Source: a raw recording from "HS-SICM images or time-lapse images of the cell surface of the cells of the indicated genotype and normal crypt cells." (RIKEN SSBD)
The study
The authors use high-speed scanning ion conductance microscopy (HS-SICM), in which a glass nanopipette maps the surface height of living cells without contact or labels. They image organoid-derived cells from normal mouse intestinal crypts, mouse intestinal tumours with combinations of driver mutations, and human colon cancer organoid lines (C3, C14, C45) with or without TGF-β.

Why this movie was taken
It is the TGF-β-stimulated recording of human line C14 (genotype unknown), the only human line that also has an unstimulated recording. There is one recording per condition. TGF-β dose and timing are not given; stimulation is inferred to precede recording. Single top-down panel; colour is relative height, dark brown low to white high (usual convention; no colour bar). 20 frames, listed as 30.2 s apart, 0 to 574 s; the 12th (332 s) is a faulty, black scan. Lateral scale is unknown, probably a membrane patch some micrometres wide, interpolated from about 50 x 50 points. Frames appear individually levelled, hiding overall rise or fall, and are not aligned, so a shift of the whole pattern may be drift. Straight vertical streaks or steps and single-point specks are probably artefacts.

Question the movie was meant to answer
What is the surface topography of TGF-β-stimulated C14 cells, and does it change over about ten minutes?

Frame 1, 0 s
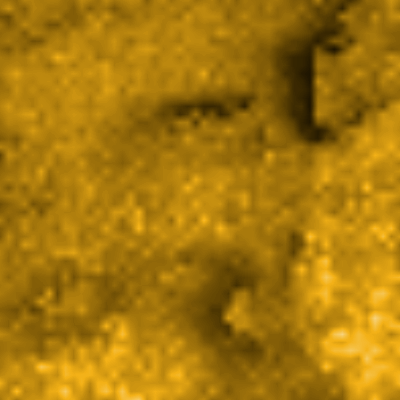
The surface here is the exposed membrane of human colon cancer cells from line C14, stretched over a cortex of actin and myosin. In other epithelia, actin bundles push this membrane into microvilli and ridges, branched actin drives ruffles, and myosin tension or endocytosis draws it inward, so nanoscale height is an indirect readout of the cortex. TGF-β normally signals through its receptors and SMAD proteins to restrain epithelial growth and, in some tumour cells, to loosen junctions and rebuild actin over hours to days. Colon cancers often lose parts of this pathway, and with C14's genotype unknown, it may or may not respond. The recording asks what relief these stimulated cells carry and whether it remodels within ten minutes.

At the start, the membrane is mostly a low, finely granular sheet, without the tall ridges of active ruffling. Two rougher areas rise above it, studded with small peaks that could be short microvilli-like protrusions, though grains near one scan point cannot be identified. A narrow cleft, a deeper hollow and a broad basin holding a small knob interrupt the sheet. These may be membrane folds, pits or cell borders; the deep hollow's straight wall is probably a scanning artefact. One frame cannot show whether TGF-β shaped any of this.

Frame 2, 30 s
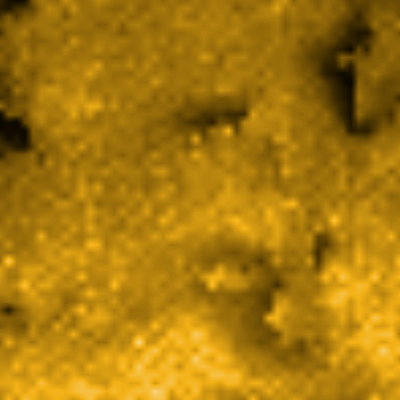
The cortex beneath this membrane keeps its main folds for 30 s, while finer relief changes around them. The deep hollow and the basin's knob both move the same way by similar amounts, so most of that motion is probably drift of the whole surface. The dark pit now at the opposite edge probably came into view with it. The cleft lags well behind, and its gap from the hollow widens. Uniform drift cannot explain that: either the membrane between them shifted, or the cleft filled at one end and opened at the other, perhaps as cortical tension changed locally.

Within the basin, a second raised lobe stands clear where only a faint rise lay before. It could be a small actin-supported protrusion, but it needs to persist. The hollow travels with its straight wall, so my earlier artefact reading looks too strong: this may be a steep membrane step, possibly sharpened by scanning. Nothing here can be assigned to TGF-β.

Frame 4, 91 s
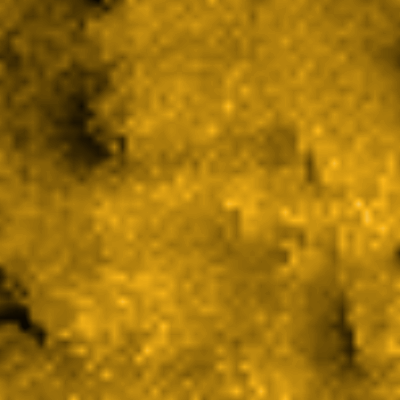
The cortex is remodelling its finer folds while the whole surface keeps sliding past the pipette. The deep hollow, the opposite pit and the basin's steep edge all shift the same way by roughly a tenth of the field per scan, so this is most simply drift; the hollow has nearly left view, and the pit and a dark crack below it are probably being uncovered.

The cleft again lags, and it shallows over two successive scans into a faint depression, which translation alone cannot explain. The membrane there is probably being pushed up or relaxing as cortical tension falls. Beside it, a faint groove sharpens into a narrow slit, so the infolding may be redistributing rather than vanishing.

The upper basin also becomes shallower, leaving a narrow trough against its steep edge. The second lobe persists as part of that edge, so it looks less like a separate protrusion than I suggested. None of this separates a TGF-β effect from ordinary cortical turnover.

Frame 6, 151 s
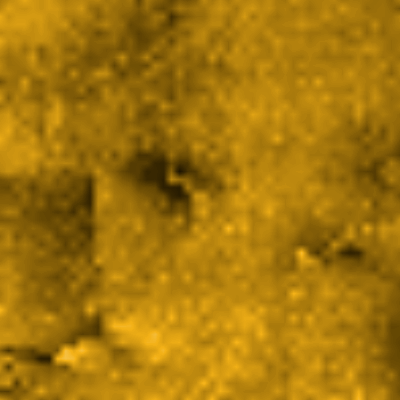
The surface's folds are changing in depth and shape without any clear overall trend, while most of the pattern keeps drifting the same way by about a tenth of the field per scan. The broad pit shrinks to a shallow notch by 121 s, then reappears deeper at 151 s with a thin raised strand across it. That could be a cortical ridge bridging a membrane fold, but the reversal within one scan argues against lasting closure, and levelling may exaggerate it.

The crack changes more consistently: a raised lip appears along its lower side and by 151 s has become a mound, possibly membrane pushed up by actin, although drift also brings in new surface. Beside it, a low area enters with unusually straight, square edges, and its wall advances faster than its neighbours, so scanning probably shapes it.

The slit at 91 s gives way to a broader hollow, weakening my idea of redistributed infolding. A link to TGF-β remains untested.

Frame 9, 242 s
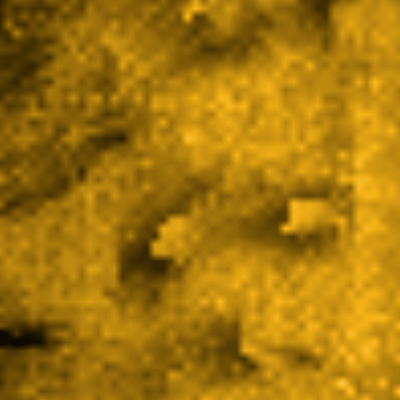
The membrane is now changing relief more strongly than drift can explain, with raised patches forming at the edges of its folds. In the pit, the thin strand gives way to a lip by 181 s, which broadens at 211 s and becomes a flat-topped plate surrounded by low membrane at 242 s. The growth spans several scans, so actin probably pushed or folded membrane into the pit; my doubt about lasting closure at 151 s was too strong.

The square low area deepens along its wall at 181 s, then mostly fills by 211 s except near its lower corner. A second plate appears nearby, and the slit beside it widens into a hollow by 242 s. The slit's straight edge barely moves while the plate shifts away, so scanning probably shapes that edge, and perhaps the sharp steps around both plates.

The pit's plate now lags behind the lower corner, suggesting local deformation or uneven drift. TGF-β's role stays unresolved.

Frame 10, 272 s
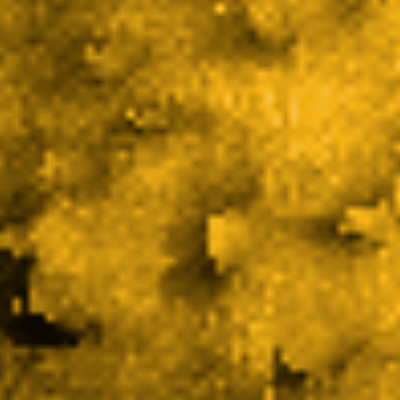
The surface keeps both raised plates for another scan, but their outlines change, so the relief seems to be cortical folds still being reshaped rather than finished structures. The second plate loses its rounded shape: a steep face remains over the hollow, while its far side blends into the neighbouring sheet. It now looks more like the lip of a fold than a free-standing protrusion. The pit around the other plate narrows to a wedge, and that plate becomes ragged, so membrane is probably filling the pit unevenly, although coarse sampling roughens such edges.

The hollow's once-straight edge now travels with the plate and softens, making it more likely to be a real membrane fold than I suggested at 242 s. The pit's plate no longer lags behind the lower corner, which argues against sustained local deformation.

A much deeper cleft, possibly a cell border, enters where drift exposes new surface. Most of its apparent growth is probably uncovering, so it is not evidence of junction loosening by TGF-β.

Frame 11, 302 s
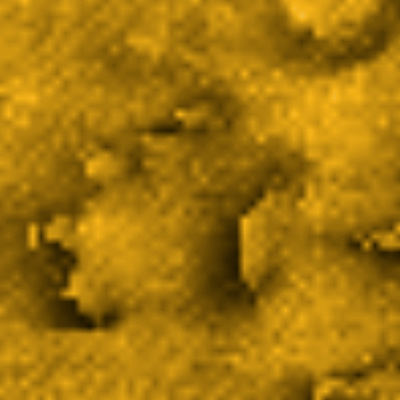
The cortex is still reshaping its folds. Beside the second plate, the shallow hollow deepens into one continuous trough as the plate's steep edge lengthens well beyond its extent at 272 s. Drift would not lengthen an edge, so the membrane probably buckled further, through local actin growth or myosin tension.

This trough and the deep cleft share a lopsided form: a steep lip facing a floor that rises gently on the other side. Steps up in that same direction have outnumbered the opposite ones since the first scan. They also do so in the unstimulated recording, whose pattern mostly drifts the other way, so scanning probably creates or exaggerates the one-sided steepness.

Drift uncovers the far side of the deep cleft, which rises back to ordinary sheet. That makes it look more like a fold or pit than the cell border I suggested. Its lower tip advances less than its wall, and the cleft looks shallower, so it may be partly filling, though levelling could contribute.

Near the upper edge, a mound rises behind a broader crescent-shaped trough. Folds are thus deepening and filling at once, with no uniform response attributable to TGF-β.

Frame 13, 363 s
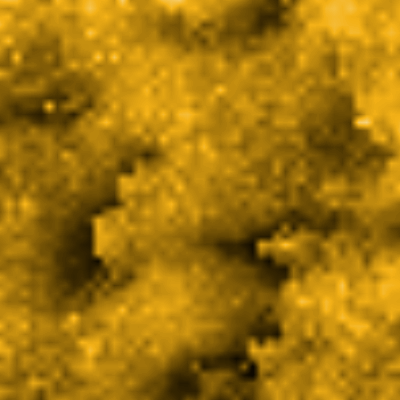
The membrane holds its main folds across the missing scan, although the field itself has jumped. Since 302 s the whole pattern has moved back by over a third of the field, against its earlier drift, probably because the stage or scan area was repositioned. Once that shift is allowed for, the relief matches as well as between ordinary neighbouring scans. The deepest fold now in view is therefore the second plate's trough, not the deep cleft, which lies outside the field. The trough's floor stays deep, while its lip turns from a straight face into a stepped one. The crescent trough and the small upper peak also survive, and the pit's first plate returns as a ragged tip over a hollow.

Below that first plate, a long ragged lip with dark hollows at its foot is new relief. Most of this membrane was in view at 272 s and was then a nearly flat sheet, so it folded within about 90 s. Local actin growth or myosin tension could have buckled it, but so could a disturbance during the jump, and tracking of the surface may not have settled.

Nearly all the steep lips face the same way, as before the jump. Relaxed ruffles could look like this, but a scanning effect is simpler, and neither reading points specifically to TGF-β.

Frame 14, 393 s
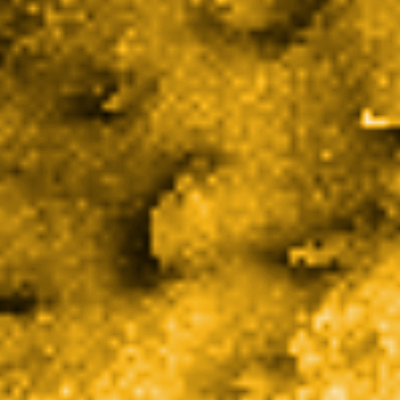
The membrane flattens its newest fold while the second plate's trough persists, so relief is being lost and kept within the same patch. Along the ragged lip that appeared at 363 s, the steep edge and the dark hollows at its foot largely give way to a gentler slope and then to raised membrane studded with small peaks. Levelling brightens this whole region but would not by itself erase steep edges, so the fold probably filled or relaxed within 30 s, through cortical actin turnover or falling tension. So fast a reversal, straight after the jump, would also fit a brief disturbance or poor tracking. The hollow under the first plate's tip also narrows to a slit.

The second plate's trough keeps its floor, and its stepped lip rounds into a smooth bulge. Lip and floor travel together, farther than the first plate's tip, so the gap between them shrinks: compression, extension of the tip or uneven drift could explain this. Such uneven change suggests local remodelling, not a uniform TGF-β response.

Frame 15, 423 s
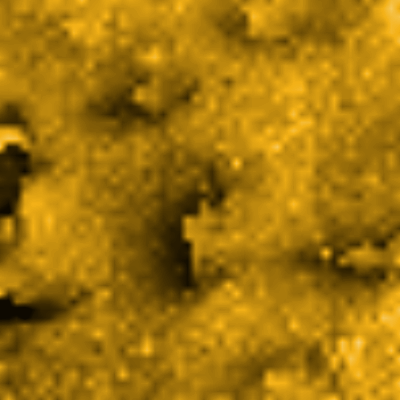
The cortex keeps the second plate's trough but reshapes its lip. Last scan's smooth bulge loses its rounded shoulder, where a dark groove now cuts in, and below it the lip becomes a straighter, notched wall. Lip and floor still travel together, so the fold persists while its edge remodels, probably through local actin turnover, although coarse sampling can roughen a steep face. The rounding lasted one scan and was not a lasting relaxation.

The first plate's tip thins, leaving a single raised point where its end should have drifted. Its gap from the trough no longer shrinks, so I should drop sustained compression as an explanation at 393 s. The crescent trough near the upper edge shallows, while the hollow around the small peak beside it spreads beneath it.

Drift is also bringing the deep cleft back into view. Its lower floor lies where the match to 302 s predicts, so this infolding has outlasted two minutes. Above it, a raised lip between dark hollows stands near an earlier mound, but not close enough to be sure it is the same one. Filling and deepening still coexist, with no uniform change to link to TGF-β.

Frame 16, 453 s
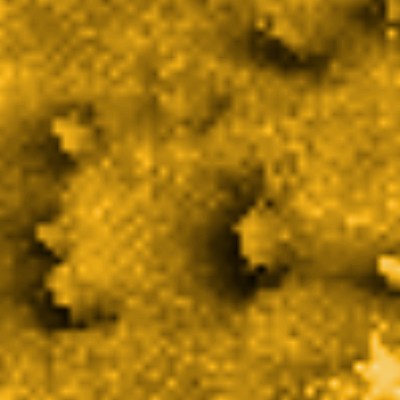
The cortex keeps its two main folds while reshaping their lips and relaxing other relief. Drift has returned much of the deep cleft, and it still has a double lip over a floor with a flat lower edge, much as at 302 s. It therefore survived two and a half minutes, half of that out of view.

The second plate's trough also survives, but its notched wall becomes a rounded lobe. A weak low area behind the wall's lower end darkens and joins the trough's floor, undercutting the lobe, while most of the groove above it fills. Probably the lip is being resculpted around a stable infolding.

In the lower corner, the tall, spiky mound stands on the peak-studded membrane that rose at 393 s and looked lower at 423 s. The patch has thus persisted for a minute, perhaps supported by actin, though levelling could cause the swings in its height.

The hollow around the small upper peak largely flattens, whereas the crescent trough at the upper edge deepens. Both reverse last scan's trends, which suggests fluctuating cortical tension, or variable tracking of steep relief, rather than steady remodelling. A TGF-β effect remains undetermined.

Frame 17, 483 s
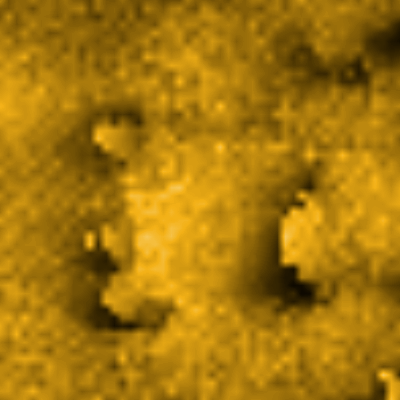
The membrane is building a raised plateau while several folds around it partly fill. Between the deep cleft and the second plate's trough, the sheet rises over a broad patch that has climbed for two scans, so actin may be pushing membrane outward, or tension there may have fallen. Its straight edge suggests scanning or levelling sharpens it. The hollow under the small lip above the deep cleft mostly fills, and the cleft's own floor is less deep, though a low pocket widens beneath its lower lip. The bright spot detached from the cleft's upper lip is too small to call a protrusion, although a similar spot stood before that lip at 302 s.

The second plate's trough endures, but its floor narrows and shallows above while staying deepest below. Its rounded lobe becomes a straighter wall again, and the undercut persists, which supports resculpting around a stable infolding. The crescent trough shallows once more, consistent with fluctuating tension or variable tracking.

The spiky mound is mostly carried out of view; a dark hollow now borders the remaining tip. Nothing here isolates a TGF-β effect.

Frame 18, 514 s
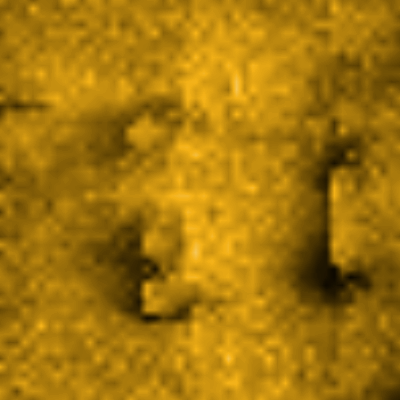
The membrane is straightening the lip of one persistent fold while another grows more continuous, so remodelling is still local. Along the second plate's trough, the slanting upper part of the lip comes into line with the lower part, so the straight face nearly doubles in length. The whole steep edge lengthens only slightly, while the floor and the undercut pocket below travel with it. The lip was therefore mostly reshaped, its upper part moving forward over the trough, rather than greatly extended; actin growth or cortical tension could do this. The straight face may be partly a scanning effect. Its crest stands out less than before, so the lip is not simply growing taller.

Beneath the deep cleft's two lips, separate low pockets join into a more continuous trough. The speck detached from its upper lip is gone, which supports not counting it as a protrusion.

The raised plateau begins to sink and blends into a broad raised band running much of the field's height, so levelling probably explains more of it than I allowed at 483 s. The crescent trough's remaining part has mostly flattened. None of this points to TGF-β specifically.

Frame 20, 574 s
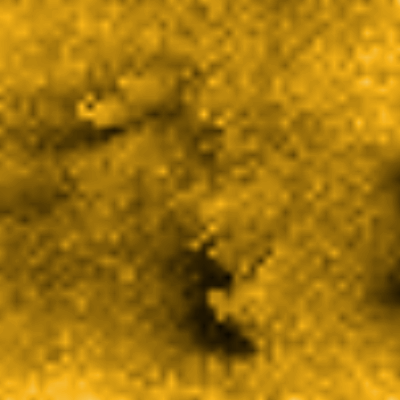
The membrane is deepening the deep cleft again as the recording ends. Between its two lips, the notch first opens into a wedge; by 574 s the low area is more than three times its extent at 514 s, its floor reaches under the lower lip, and that lip shrinks to a small projection. The same trend over two scans exceeds drift, so membrane was probably drawn inward by myosin tension or lip actin was lost, though levelling may exaggerate depth. Because this cleft was deep at 272 s and shallower from 302 s, it seems to have partly filled and deepened again, rather than deepening steadily. The fold above nearly flattens.

Near the entering edge, a dark slit gains a square raised bar, then an irregular ridge above an oblique trough. The bar's square shape is probably scanning; the ridge may be partly uncovered. The raised plateau sinks back to ordinary height and its band fades, so that rise was brief, whether real or made by levelling. The second plate's trough, still deep at 544 s, mostly drifts out.

Over ten minutes, these C14 cells show local, uneven remodelling around a few lasting folds, without a net trend; attributing it to TGF-β requires a matched unstimulated comparison and replicates.

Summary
The exposed membrane of these C14 cells lies over an actin–myosin cortex. In other epithelia, actin pushes it into ridges and myosin tension or endocytosis draws it inward. Here it was a finely granular sheet with scattered folds, sliding past the pipette by about a tenth of the field per scan, except for one jump back by over a third of the field across the missing scan. A cleft shallowed by 91 s. A thin strand at 151 s was followed by a lip, then a raised plate in the same pit by 242 s. A second plate's trough, open by 242 s, was still deep at 544 s, while its lip was straight (302 s), stepped (363 s), rounded (393 s), notched (423 s), lobed (453 s) and straight again (514 s). A deep cleft, seen from 272 s, left view with the jump, returned from 423 s and enlarged between 514 and 574 s as its lip shrank. A ragged fold present at 363 s, on membrane that was flat at 272 s, had largely gone by 393 s. Folding and relaxation coexisted, probably through local actin turnover and tension changes, although neither was labelled.

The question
Partly answered. The stimulated cells carry a granular surface broken by pits, raised lips and folds, clearest at 363, 453 and 574 s. It does change within ten minutes: the plate forming from 151 to 242 s, the trough's reshaped lip from 302 to 514 s and the cleft enlarging to 574 s exceed simple drift. Drift replaced the starting membrane, so the frames at 0 and 574 s show different places, but the trough and the cleft can each be followed for about five minutes. "No net trend" rests on those folds plus successive patches. Levelling also hides overall height change. In the unstimulated C14 recording the surface carries rounded knobs and few deep pits, and its height contrast is about 40% weaker, if both recordings share a height scale. Its relief also changes from scan to scan, at a broadly similar rate, so remodelling by itself is not a TGF-β effect. With one recording per condition, the difference in form could be chance, place or cell state; replicates and proof that C14 responds are needed.

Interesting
1. A long ragged fold stands at 363 s where the same membrane was nearly flat at 272 s, and largely relaxes by 393 s, leaving a raised patch studded with peaks. The cortex may buckle and recover within a minute or two. Confidence is moderate that relief changed, low for a cellular cause, since the field jump and faulty scan came just before. Uninterrupted scans with live actin imaging, and a deliberate stage step as a control, would separate these.

2. The trough and the deep cleft outlast repeated reshaping of their lips for about five minutes (242 to 544 s and 272 to 574 s). A stable cortical anchor or junction may hold the floor while lip actin turns over. Confidence is good for persistence, low for mechanism. Junction and actin markers, with Arp2/3 or myosin inhibition, would test it.

3. The cleft is deep at 272 s, shallower from 302 to 514 s, and enlarges again to 574 s while its lip shrinks, possibly as myosin tension fluctuates or lip actin is lost. Confidence is moderate for the shape change, low for cause. Its steep lip faces the way most steps face in both C14 recordings, despite their different drift, so lip direction is probably a scanning effect and is not evidence of ruffling or migration. Finer, faster scans with reversed direction and unlevelled height, myosin inhibition and endocytic tracers could distinguish these from membrane uptake.

